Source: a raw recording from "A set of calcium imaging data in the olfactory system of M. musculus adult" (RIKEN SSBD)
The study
In vivo two-photon GCaMP imaging of sensory neurons, their axon terminals and mitral/tufted cells, collected to compare activity during different nasal airflows and during odors at several dilutions. This is one recording of many, not chosen for what it shows; it may be uneventful.

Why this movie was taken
It is a valeraldehyde 1:1000 trial with one artificial sniff per 0.6 s (odor, dilution and airflow inferred from labels and the series' signals). The target is mitral/tufted cells, inferred to be dendrites in glomeruli; no structure is labelled. Both panels show the same 509 x 24 µm strip. Top: GCaMP fluorescence, gray. Bottom: dF/F against the mean of 41-46 s: black no change, red +30%, yellow +80%, white +150% or more, blue -25%, cyan -50%; 4 µm blur, offset not subtracted. 188 frames, 0.106 s apart, each the mean of 3 scans, cover 41.0-60.8 s of 315 s. Odor times are not recorded; the first of six onsets is inferred at about 48 s from sampled trials of the series. No motion or bleaching correction; focus drift can mimic signal.

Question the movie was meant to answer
Does fluorescence in this strip change with the sniff cycle or around the inferred odor time, and if so where and in which direction?

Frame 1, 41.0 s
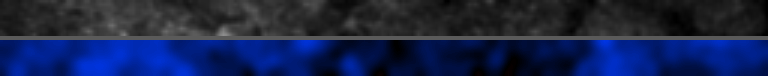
Mitral and tufted cells, the output neurons of the olfactory bulb, are the inferred source of this GCaMP signal. The mottled fluorescence broken by dark gaps fits dendritic tufts packed into glomeruli, though no glomerular border or single dendrite can be identified here. In each glomerulus, sensory axons expressing the same odorant receptor release glutamate onto these tufts. Depolarization and spikes then admit calcium, which GCaMP reports with a lag, while periglomerular and granule cell inhibition shapes and can suppress the output. From other work, many sensory neurons also respond to the mechanical force of airflow, so sniffing alone can pace the bulb before any odor arrives. The trial probably asks how valeraldehyde adds to, or subtracts from, that rhythm at one artificial sniff per 0.6 s, about six frames per cycle.

This frame comes about 7 s before the inferred odor. Calcium signal lies below its own baseline average across most of the strip, by up to about a quarter in some patches, and stays near average in a stretch just past the middle. Because that average spans several sniffs, the tufts are probably in a trough between airflow-driven inputs. A focus shift could also dim the tissue broadly, and one frame cannot separate the two; a rebound within a few hundred milliseconds, repeating every 0.6 s, would favor the sniff rhythm.

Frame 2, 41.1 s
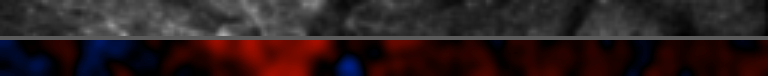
Calcium probably rises in the mitral and tufted cell tufts as a new airflow-driven input reaches them, well before the inferred odor. Within one frame, about 0.1 s, most of the strip goes from below its baseline average to near or slightly above it. The strongest patch, just short of the middle, climbs from about 12% below average to about 13% above, locally 20%. The tissue at the near end and a small spot beside that patch stay slightly below average. Such unevenness would fit glomeruli whose receptor types differ in sensitivity to airflow, or in local inhibition, with synchronous glutamate release recruiting some tufts more than others.

This is the quick rebound the sniff explanation called for, and fast GCaMP variants can rise this quickly. Fine processes brighten in place, with no sideways shift and no gain in sharpness relative to their surroundings, so refocusing is not needed to explain the rise. A small movement in depth cannot be excluded from two frames; repetition every 0.6 s in the same patches would favor the sniff rhythm.

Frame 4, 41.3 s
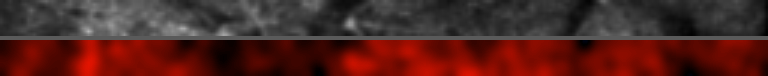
Most of the strip's mitral and tufted dendrites now probably share a calcium rise, but not in step, as if inputs or inhibition differ in timing between glomeruli. At 41.2 s GCaMP signal is above its baseline average almost everywhere, including the near end that lagged a frame earlier. By 41.3 s the early-rising patch just short of the middle has fallen from about 17 to 6% above average, while tissue on both sides stays about 12 to 17% above it, locally nearly 30%. The earlier unevenness was therefore partly a matter of timing, not only of sensitivity to airflow. In other work, mitral and tufted cells lock to different phases of the sniff even without odor, and an early hyperpolarization confines tufted cell odor responses [PMC7378796].

The indicator variant is unrecorded, so a partial fall within 0.1 s does not by itself argue against calcium. The small spot between the patch and the middle, dim at 41.1 s, now becomes a bright point without moving, so it may be a process that simply follows later.

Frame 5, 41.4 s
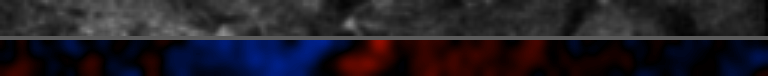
The shared calcium rise is ending across most of the inferred mitral and tufted tufts, probably because airflow-driven glutamate release has paused and inhibition and calcium extrusion now dominate. Within 0.1 s the near and far ends fall from above their baseline average to about average. The patch short of the middle, first to peak and first to fall, drops lowest, roughly 10% below average, while tissue just past the middle stays about 5% elevated. That order supports a phase difference between neighboring regions, perhaps separate glomeruli.

Trough, rise and fall have taken about 0.4 s, which could fit one 0.6 s sniff cycle, with the next rise due near 41.7 s. A fall this quick suits a fast GCaMP variant if the tufts carry tonic calcium above which each sniff adds only a little. Near the near end the same bright structures dim in place, arguing against a sideways shift, though a small change in depth is harder to exclude.

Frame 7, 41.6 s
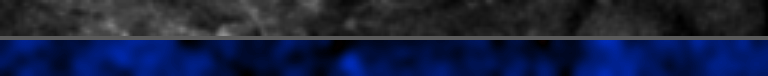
The inferred mitral and tufted tufts pass through a second strip-wide calcium trough, and one region is already leaving it, probably as the next airflow-driven glutamate release begins there. At 41.5 s GCaMP signal is below average almost everywhere, and lowest in the patch short of the middle, by about 19% on average and 28% locally. By 41.6 s that patch is within 5% of average, while most other tissue stays about 6 to 12% down. The same patch led the first rise, and about 0.5 s separates the two troughs, within a frame of the 0.6 s sniff period. This first repeat of timing and order favors a cycle, with this region perhaps receiving input earliest.

The bright point between the patch and the middle dims as the patch recovers, as it did at the start of the previous cycle. Because no structure is displaced, a process that follows about 0.1 s behind the patch explains these opposite changes better than sideways movement does; a small cyclic shift in depth stays possible.

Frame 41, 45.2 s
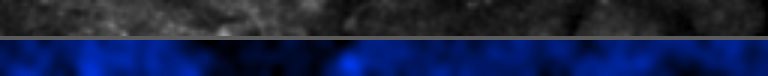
The inferred mitral and tufted tufts keep a stable rhythm before the inferred odor, probably because each artificial sniff renews sensory input and inhibition and calcium clearance then end the response. At 45.2 s the tissue is nearly where it was 3.6 s, or six 0.6 s sniffs, earlier: most GCaMP signal is below average, while the patch short of the middle has recovered close to it. That patch keeps rising and falling about 0.05 s, or half a frame, ahead of its neighbors. The swing holds to the 0.6 s period without visible build-up or adaptation. In what looks like the same strip under continuous airflow, almost no swing remains at this period, which ties the rhythm to the airflow pulses rather than to the animal's own breathing.

The bright point beside the patch brightens late in each cycle, and the tissue shows no rhythmic sideways shift. Staggered glomerular input therefore fits better than tissue movement, although airflow pulses could still cause a small movement in depth.

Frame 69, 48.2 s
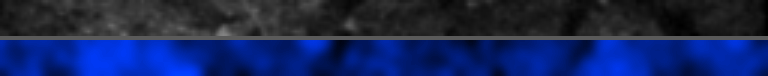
The inferred mitral and tufted tufts are still following the sniff rhythm, with no clear odor-driven change as the inferred onset of about 48 s arrives. The latest cycle again has the patch short of the middle rising first, near 47.7 s, and falling first. The rest of the strip peaks around 47.9 s at roughly 9 to 15% above average, within the range of earlier cycles. By 48.2 s all regions are low again.

This trough looks deeper than at 45.2 s, especially in the leading patch and near end, but the depth resembles that at 47.6 s. Five sniffs would put this frame slightly earlier in the cycle, before the patch has recovered, so suppression by valeraldehyde need not be invoked. Odor delivery, receptor transduction and GCaMP lag could also delay any response. The bright point again peaks late and fades without being displaced, as a late-phase process would, so the steady stagger still favors calcium over movement.

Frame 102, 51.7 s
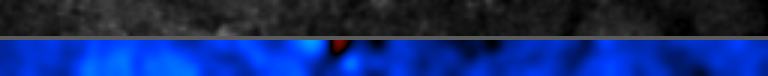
The inferred mitral and tufted tufts have just fired a massive strip-wide response and are now in the undershoot that follows, as if a strong input ended and left inhibition in charge. After one more ordinary sniff peaking near 48.4 s, GCaMP signal jumps from 48.7 s within two or three frames. It exceeds 150% above average just past the middle, reaches about 120% at the near end and far side, and only 40 to 70% in the patch short of the middle. It stays high for about 1 s with a dip near 49.3 s, then returns to average by about 50.2 s, latest just past the middle. Calcium next falls to a floor near 51.2 s, almost 40% below average at the near end. The sniff rhythm is nearly lost there until a weak peak at 51.4 to 51.5 s, while the patch keeps a reduced one.

Valeraldehyde reaching the receptors is the likely cause, about 0.7 s after the inferred onset. The continuous-airflow trial shows the same rise, dip and undershoot at the same times, so sniff pulses are not required for any of them. In slices, mitral cells hyperpolarize after firing through potassium currents and dendrodendritic inhibition [PMC4463813]; either could act here. A sub-average floor implies tonic calcium beforehand. Structures dim in place, and a small spot that stays above average also does so in the continuous-airflow trial, so slow decay explains it better than displacement.

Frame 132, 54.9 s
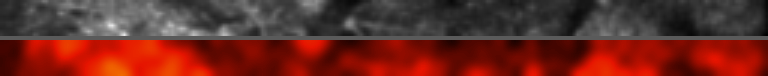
The inferred mitral and tufted tufts have swung from undershoot to stronger sniff-paced activity, about 7 s after the inferred odor onset. The first clear sniff response returns at 52.0 s, largest beyond the far gap and at the near end and weak just past the middle, which rejoins fully by 52.7 s. Peaks then grow to 53.8 s, when the near end averages almost 70% above the pre-odor mean, against about 10 to 25% before. The next peak, at 54.5 s, averages about 60%, and the trough at 54.8 s is only near that mean. The patch short of the middle gains little: it peaks a frame earlier at about 23% and drops below average while its neighbors are still high.

Reduced inhibition could let each sniff drive the tufts harder, or lingering odor and a tonic depolarization could lift both peaks and troughs; these remain guesses. The continuous-airflow trial also rises above its baseline after the undershoot, so the added drive does not depend on sniff pulses. Each fall takes about 0.3 s, with a time constant similar to the fall after the large response, as expected if the indicator sets the pace. The bright point and fine processes regain their earlier pattern in place, as rising calcium would make them do.

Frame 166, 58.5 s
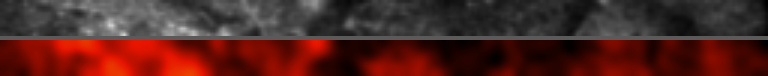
The inferred mitral and tufted tufts still respond more strongly to each sniff than before the odor, so the enhanced state lasts well beyond a few sniffs, about 10 s after the inferred onset. Near-end peaks reach about 67% above the pre-odor mean at 55.6 s and ease to about 51% by 58.1 s, and tissue just past the middle and beyond the far gap declines as well. The easing is therefore gradual and shared: six sniffs after 54.9 s, at a similar phase, signal is lower in most regions, and the intervening trough at 58.4 s sits slightly below the mean.

The patch short of the middle still falls first, reaching about 15% below the mean by 58.3 s, and its swing is barely larger than before the odor. Its output may be cut short by earlier inhibition than its neighbors', or it may simply receive little of the added drive. The tissue keeps its place and texture through these cycles, so cyclic movement is not the simplest account, but valeraldehyde's role remains a guess.

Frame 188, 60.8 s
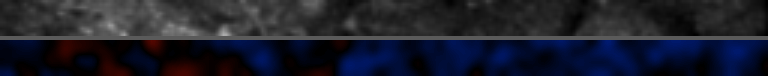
The inferred mitral and tufted tufts still gain more calcium per sniff than before the odor, but they are returning toward low levels between sniffs. In the last cycle the near end peaks at 60.4 s at about 48% above the pre-odor mean, a little below its 58.1 s peak of about 51% and well below the earlier high. Most tissue then falls about 7 to 12% below the mean by 60.7 s, not yet as deep as typical pre-odor troughs. Both peaks and troughs have thus eased, as if a sustained component faded while an enlarged phasic swing, perhaps stronger drive or weaker inhibition at the peak, outlasted it.

The patch short of the middle still falls first, to about 20% below the mean, its usual pre-odor depth, consistent with an earlier input or faster inhibition there. Fluorescence follows the sniff period through most of the recording, interrupted by a large rise and an undershoot after the inferred onset, then enlarged. Without recorded odor times or a no-odor trial, valeraldehyde as the cause stays unproven.

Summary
In the olfactory bulb, receptor axons release glutamate onto mitral and tufted dendrites, and local inhibition shapes the resulting calcium signal. The inferred tufts showed four states. From 41.0 to about 48.6 s, calcium rose and fell with each 0.6 s sniff, peaking about 10 to 25% above baseline, with the patch short of the middle leading its neighbors by about 0.05 s. From about 48.7 to 50.1 s GCaMP signal rose steeply across the whole strip and held for about 1 s with a dip near 49.3 s. It passed 150% above baseline just past the middle, reached about 120% at the near end and far side, and only 40 to 70% in the leading patch. A trough followed until about 51.9 s, almost 40% below baseline at the near end, with the sniff rhythm weak or lost outside the patch. From 52.0 s to the end, sniff-paced peaks were enlarged, highest near 53.8 to 55.6 s and then easing. Probably odor input strongly excited these tufts, inhibition or after-hyperpolarization followed, and sniff-driven gain stayed raised.

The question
Fluorescence does change with both. Before the inferred odor every region follows the sniff cycle at 0.600 s. A companion recording of what looks like the same strip under continuous airflow shows almost no swing at that period, so the rhythm comes from the airflow pulses. Around the inferred odor time the whole strip goes up at 48.7 s, most strongly just past the middle, and back to average by about 50.2 s. Most of it then goes down until about 51.9 s, least just past the middle, and afterwards shows larger sniff peaks everywhere but the leading patch, whose swing hardly grows. The continuous-airflow recording repeats the rise, undershoot and later elevation at nearly the same times, which suggests a delivered stimulus rather than chance focus drift. No sideways shift accompanies any of these changes. Odor times are unrecorded and neither trial lacks odor, so valeraldehyde as the cause, and any small focus contribution, stay unproven.

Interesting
1. Calcium rises, then undershoots with weak sniff modulation. The floor shows that the baseline itself held tonic calcium. Periglomerular or granule cell inhibition, potassium-driven after-hyperpolarization or a loss of receptor drive could each produce it. I am confident of the sequence, less of the mechanism. The display ceiling hides the true peak just past the middle. Repeat the trial with glutamate imaging, weaker odor and local GABA receptor block.

2. Near-end sniff peaks stay at about two to four times their earlier height for almost 9 s, but the peak-to-trough swing grows only about 1.5 to 2 times; the rest is a raised mean. Continuous airflow gives a raised mean too, which fades over several seconds. This could be residual odor, sensitized receptor neurons or reduced inhibition. Confidence is moderate. Measure odor with a photoionization detector, image axon terminals alongside the tufts, and include clean-air trials.

3. The patch short of the middle leads by about half a frame before and after the event, responds least to the event and gains little afterwards. It may be a glomerulus with earlier airflow input, faster inhibition and weaker valeraldehyde drive. The order is secure, since it repeats in every stretch measured, but its neural origin is not. Image faster with a calcium-insensitive reference dye, and vary the sniff period independently of breathing.

